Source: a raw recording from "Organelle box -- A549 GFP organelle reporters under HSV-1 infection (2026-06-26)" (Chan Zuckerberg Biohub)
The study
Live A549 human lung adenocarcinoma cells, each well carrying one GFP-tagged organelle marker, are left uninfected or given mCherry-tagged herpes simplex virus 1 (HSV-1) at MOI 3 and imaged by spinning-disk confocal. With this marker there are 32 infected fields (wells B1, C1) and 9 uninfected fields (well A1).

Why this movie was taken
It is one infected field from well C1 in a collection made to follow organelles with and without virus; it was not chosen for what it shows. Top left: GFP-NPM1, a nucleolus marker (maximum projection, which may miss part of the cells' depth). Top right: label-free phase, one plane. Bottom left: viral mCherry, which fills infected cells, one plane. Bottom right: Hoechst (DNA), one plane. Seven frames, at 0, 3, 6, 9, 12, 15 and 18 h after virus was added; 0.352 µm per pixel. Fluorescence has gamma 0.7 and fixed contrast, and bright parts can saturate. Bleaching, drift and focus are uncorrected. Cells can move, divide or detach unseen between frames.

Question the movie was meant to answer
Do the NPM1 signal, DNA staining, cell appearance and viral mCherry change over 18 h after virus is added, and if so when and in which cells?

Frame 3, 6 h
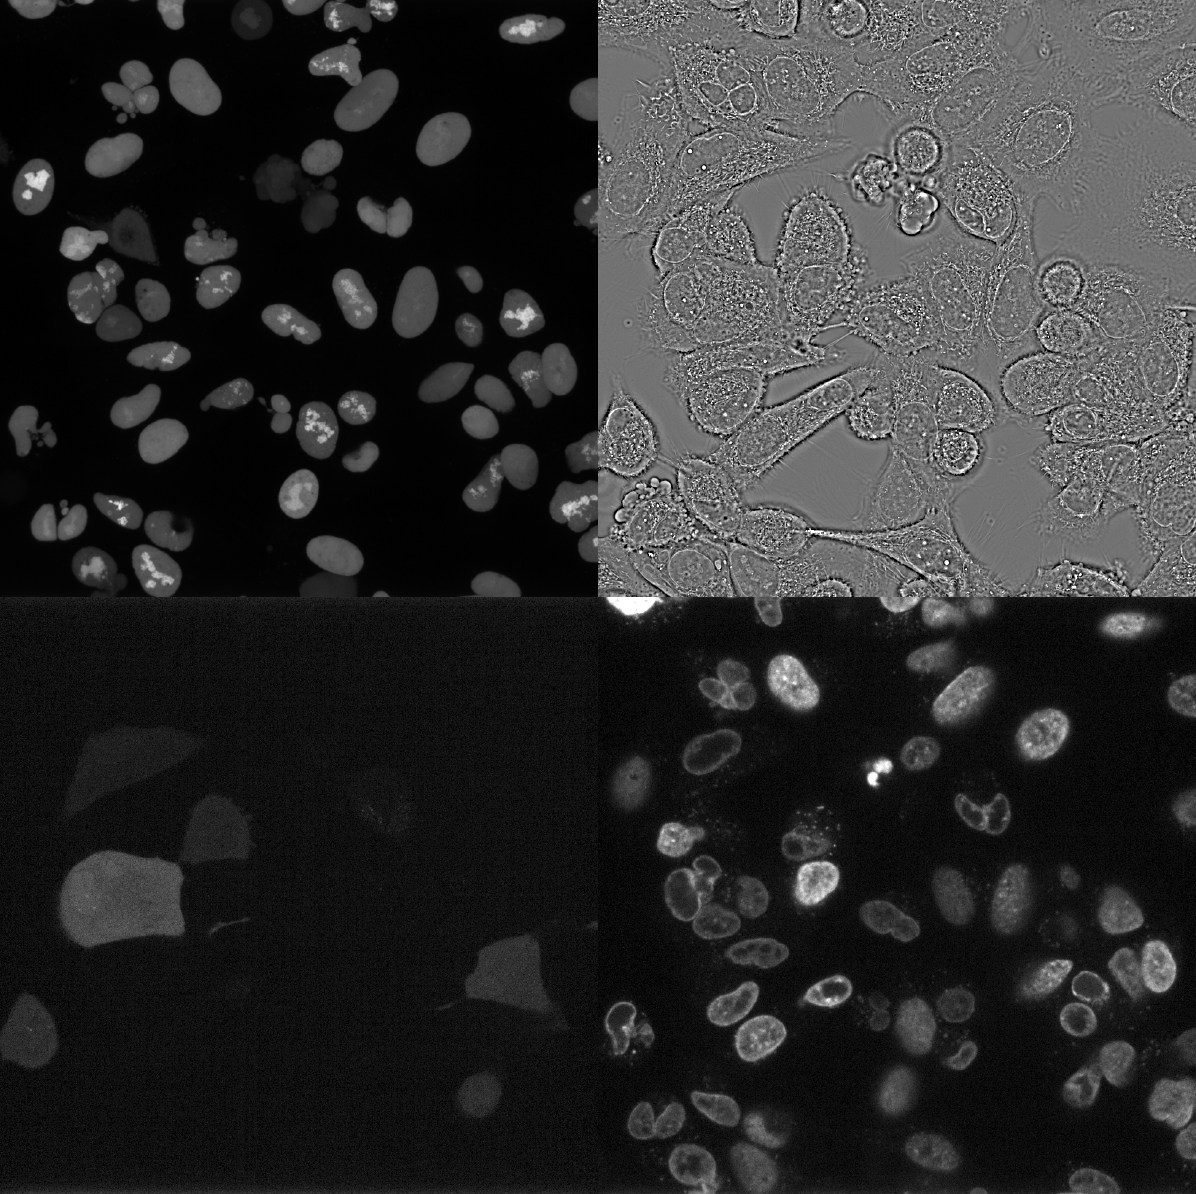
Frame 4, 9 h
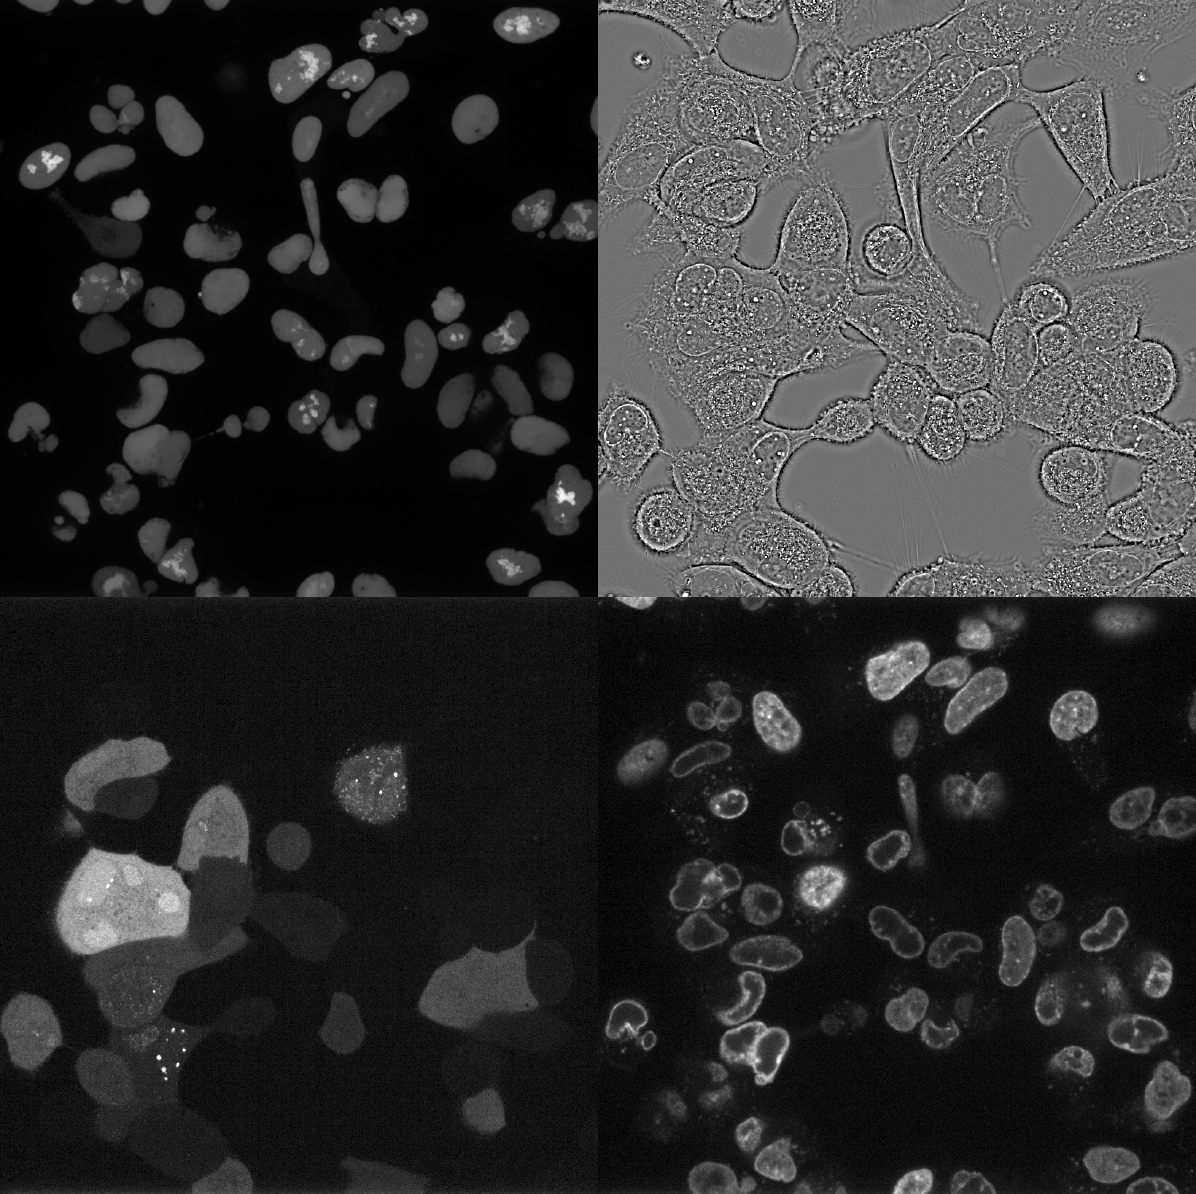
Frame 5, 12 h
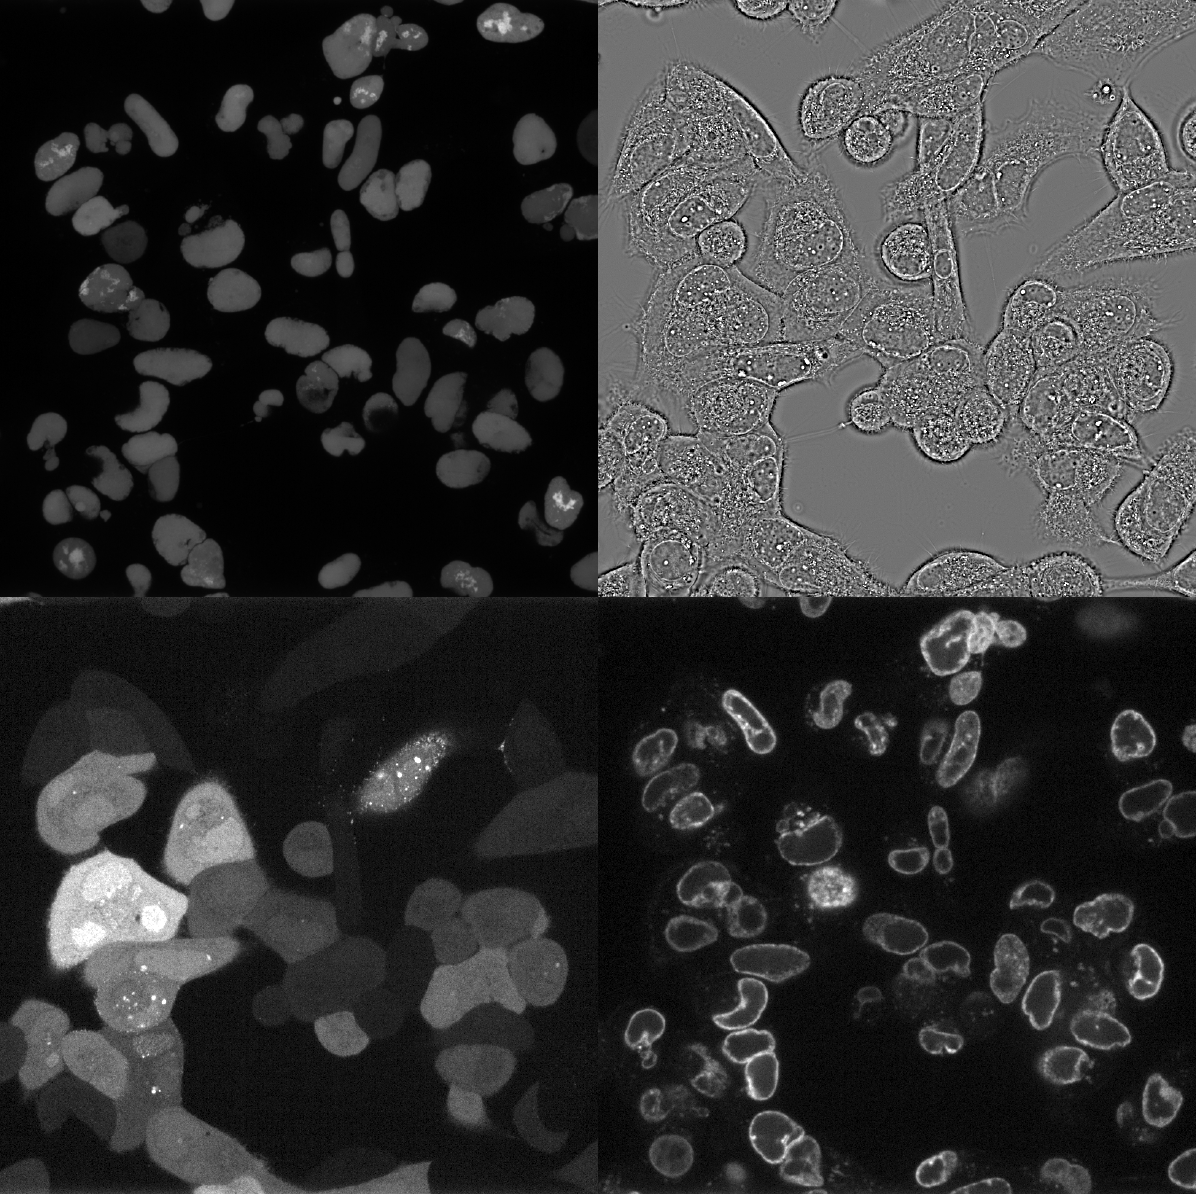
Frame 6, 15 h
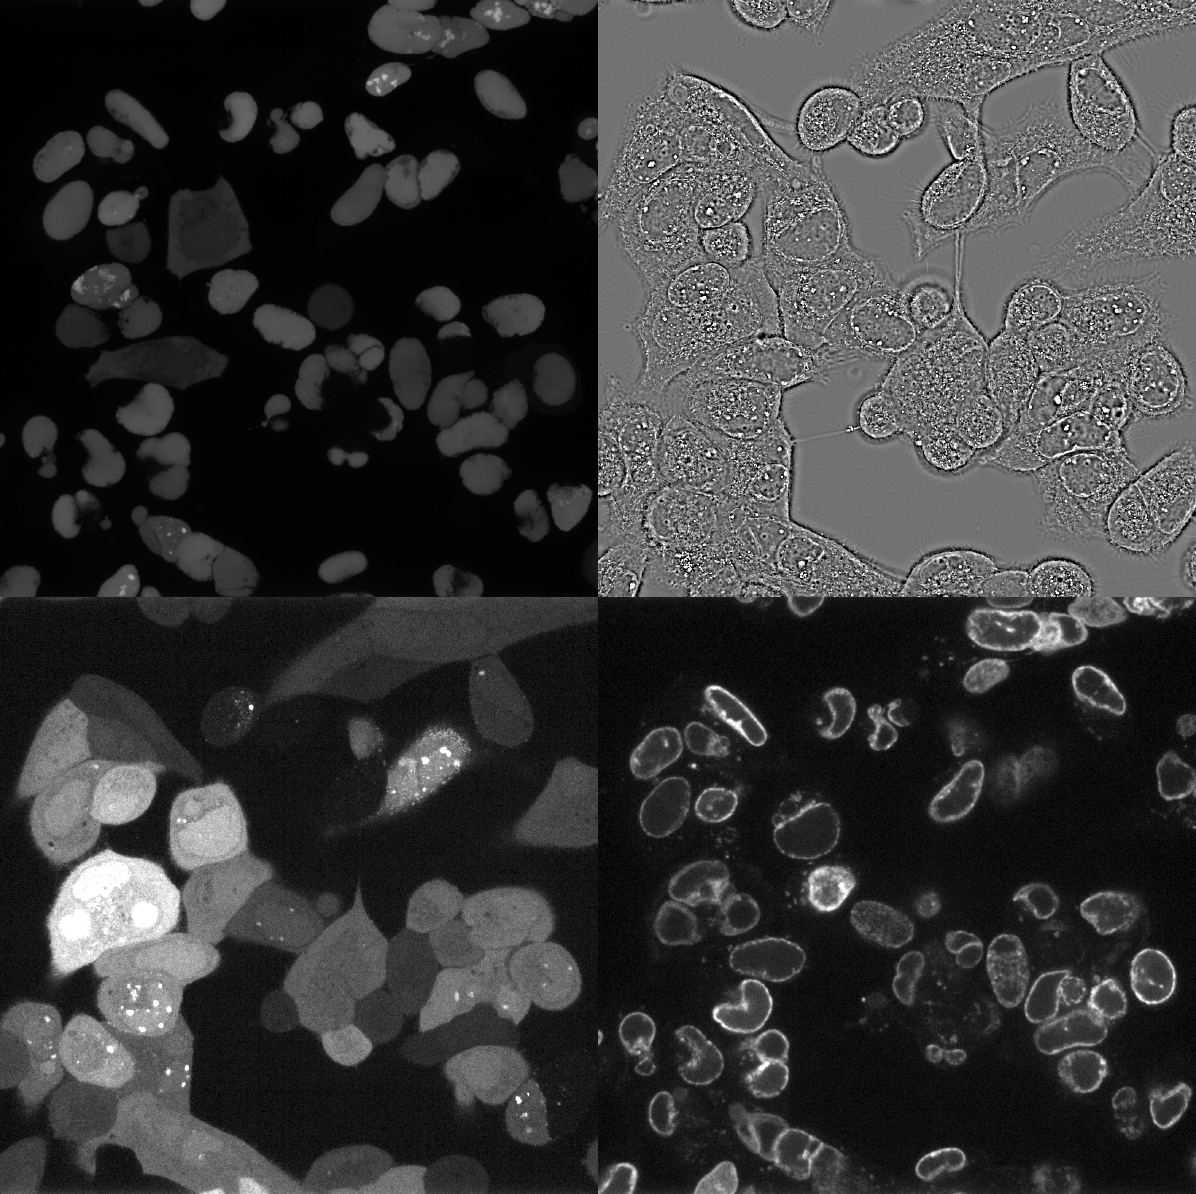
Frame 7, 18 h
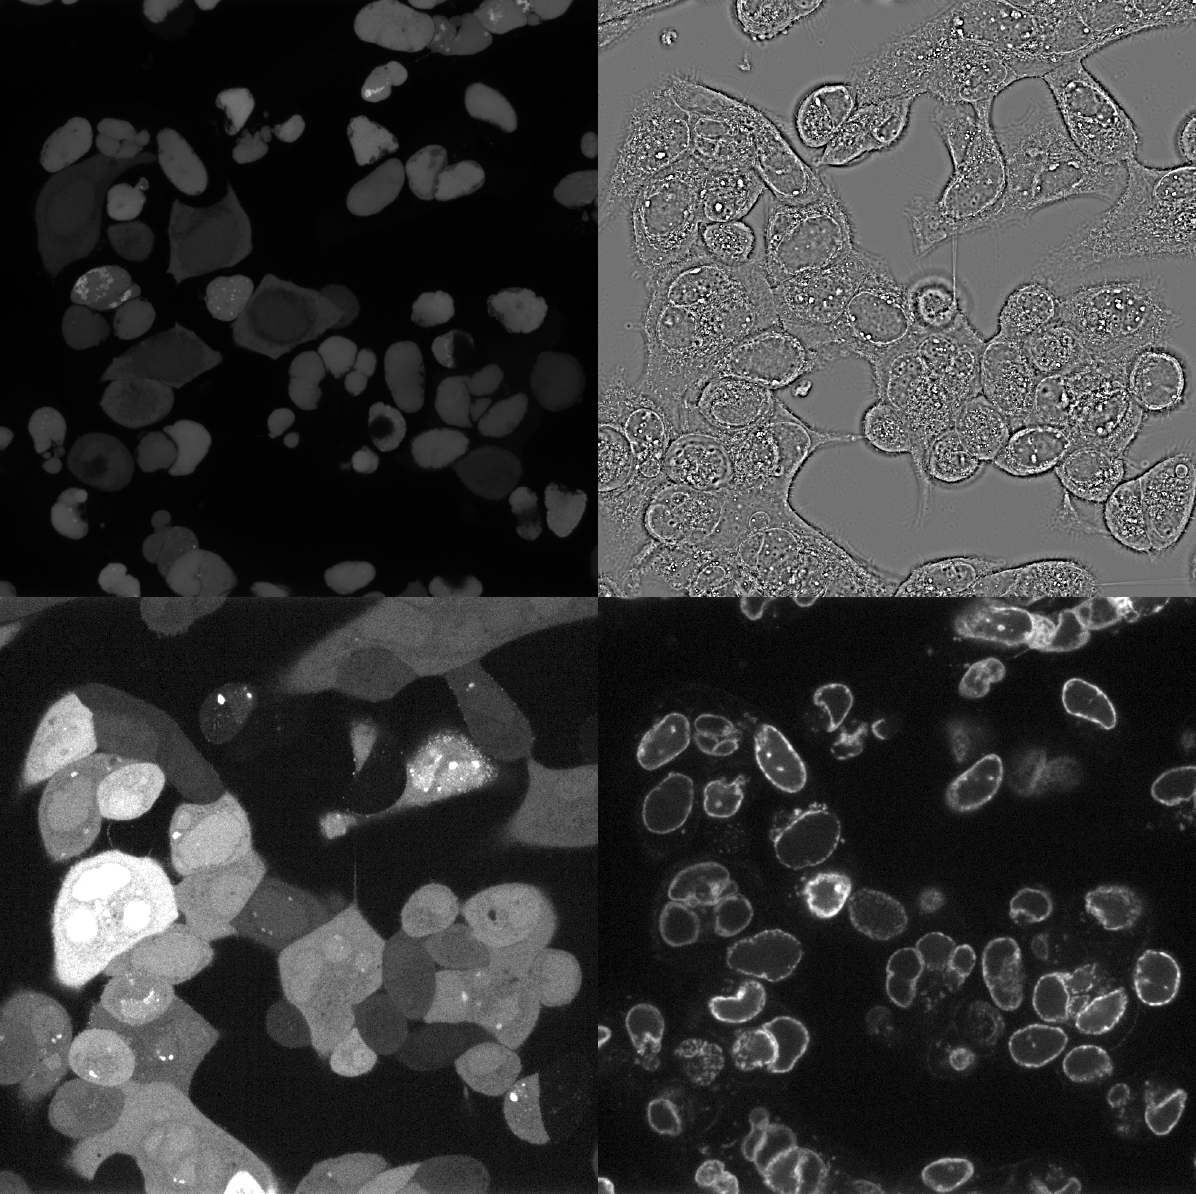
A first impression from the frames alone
NPM1 escapes into the whole cell late in infection while marginated chromatin stays in place. Seen: in at least three cells at 15 h and five more at 18 h, NPM1 that had been nuclear dimly fills the cell outline, while Hoechst still forms a rim in most of them. Reporter level does not predict it: a moderate-mCherry cell leaks, while the brightest cell keeps nuclear NPM1. Known: HSV-1 disperses NPM1 from nucleoli, and other work reports late pore and envelope damage. Inferred: the nucleus becomes permeable to protein before chromatin is released, or NPM1 import and retention fail selectively.

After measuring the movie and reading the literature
Some infected nuclei lose NPM1; DNA rim stays
Late in herpes infection, six tracked cells in one field went from almost all of the protein NPM1 in the nucleus to a similar level throughout the cell between two images three hours apart, and five of the six still had their DNA arranged as a rim.

The cause is not tested. No inert nuclear reporter, lamin, death marker or z-stack was available, and no tool calls remained. What can be stated is a change in where NPM1 sits.

In the main movie, eight cells were followed by hand. In 6 of 6 with usable before and after values, NPM1 went from roughly 30-50 times brighter in the nucleus than in the cytoplasm to 0.9-1.3 within one 3-h interval. One more ends diffuse without a usable start, and one is partial. Summed signal was conserved within 13% in three of five cells but fell to 0.75 and 0.59 in two. A Hoechst rim remained in 5 of 6; in two of those it weakened, and R1 had none by this measure. mCherry stayed in the cell outline in 5 of 5, although nuclear mCherry fell in R1.

Late whole-cell NPM1 was seen in 3 of 3 other infected movies, covering both wells. Ten of 11 cells there reach a ratio near or below 1, but only two have clean earlier values. At 18 h the intermediate-NPM1 area is 5.5-14% of infected fields and 0-1.4% of two uninfected fields. Control whole-cell signal was mitotic or early-G1 where resolved, but two of 11 regions were not resolved. Diffuse cells also existed at 0 h in infected wells and lasted too long for mitosis, so not every diffuse cell is virus-caused. One B1 leaker had no mCherry above background.

Projection: NPM1 is a maximum projection that may miss depth. It cannot easily make a nucleus fall from about 0.2 to 0.05, since that column would keep its brightest plane and Hoechst still shows the nucleus. But cytoplasm above or below can pull the later ratio toward 1, so near-equality does not separate mixing from export. Sums are approximate, mCherry and Hoechst are single planes, and 3-h sampling hides speed.

Leakers had higher mCherry than retaining nuclei (p=0.036), against the first reader, though the brightest cell retained NPM1.

Barrier failure is my leading inference (0.5); NPM1-specific transport or retention failure remains close (0.35). PMC6584977 already shows dilated pores and envelope impairment in fixed HSV-1-infected cells. What remains new is live, per-cell NPM1 redistribution with the DNA rim kept. The directly relevant pore-gating paper could not be opened.

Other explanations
1. NPM1-specific export, failed import or failed retention: not excluded. NPM1 shuttles, and some cells end at N/C 0.6-0.9. The multinucleate B1 cell does not decide, because cell-wide import failure would also empty its nuclei. About 0.35.
2. Early death signalling or membrane damage: mCherry retention speaks against gross lysis in 5 of 5 cells, but caspase action is untested. One B1 leaker (field 15, cell d) has mCherry at background (0.022), so neither its infection nor its membrane state is shown. About 0.12.
3. Mitotic envelope breakdown: explains the resolved control cells; does not fit the five cells with an interphase rim. About 0.02 for those five.
4. Infection-independent diffuse cells: present from 0 h in the main movie and in B1 field 15, long-lasting and so not mitosis; possibly dead or damaged cells, unresolved. They do not explain the tracked cells, which had nuclear NPM1 one frame earlier, but they would inflate simple counts.
5. Overlap, bleed-through, gamma, focus: about 0.01 for the nuclear drop; see the projection limit in the report. Fusion with a neighbour does not by itself empty the nucleus.

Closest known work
Nearest opened: PMC6584977 (passages). HSV-1 in Vero cells, fixed, mainly 12-16 h: pores dilate, the envelope is impaired, nuclear material protrudes into cytoplasm, helped by Us3. Same: late nuclear envelope/pore damage. Left as new here: live before/after redistribution of a host nuclear protein in individual cells with the DNA rim kept. Whether it has the same cause is untested.
PMC3019417 (opened): HSV-1 redistributes B23/NPM1, involving UL24. Same protein and virus; no whole-cell release described.
PMC10535440 (passages): UL24 and B23; no whole-cell NPM1 result in the passages read.
PMC5378911 (passages): channels in marginated chromatin; no protein leak in the passages read.
PMC12666860 (passages): review; HSV-1 passages concern entry and mRNA export.
PMC13710640 (abstract only): cytoplasmic TDP-43 not detected in HSV-1 infection; a nuclear protein that did not leak under those conditions, so it speaks against a general leak there.
PMC2519620 (nuclear pore composition and gating in HSV-infected cells): directly relevant, not in the open collection, content unknown to this report.

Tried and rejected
Withdrawn from the first draft: 'all-or-none' (partial cells: right rounded; B1 field 0 cells b at 15 h and e); 'three nuclei of a syncytium emptied together' as evidence (only one nucleus was measured, its earlier cytoplasm spot was on a neighbouring nucleus, and another nucleus was already dim at 9-12 h); 'N/C about 1 favours passive mixing'; and the statement that control daughters all measured 5.9 or more.
Control spots: usable 5.9, 14, 35, 26; two of about 135 fell on background; one gave 1.1 at Hoechst 0.01, i.e. off the nucleus, so it is uninterpretable.
Failed spots: retB and retC; later cytoplasm spots of B1 field 0 cell a and field 15 cell a drifted off the cell. Automatic rim segmentation was not used. Intermediate regions include mitotic cells and dim nuclei, so they are an area measure only. Infected nuclear NPM1 also declines generally (0.24->0.14) while controls stay stable; this does not explain redistribution. Two searches were refused.

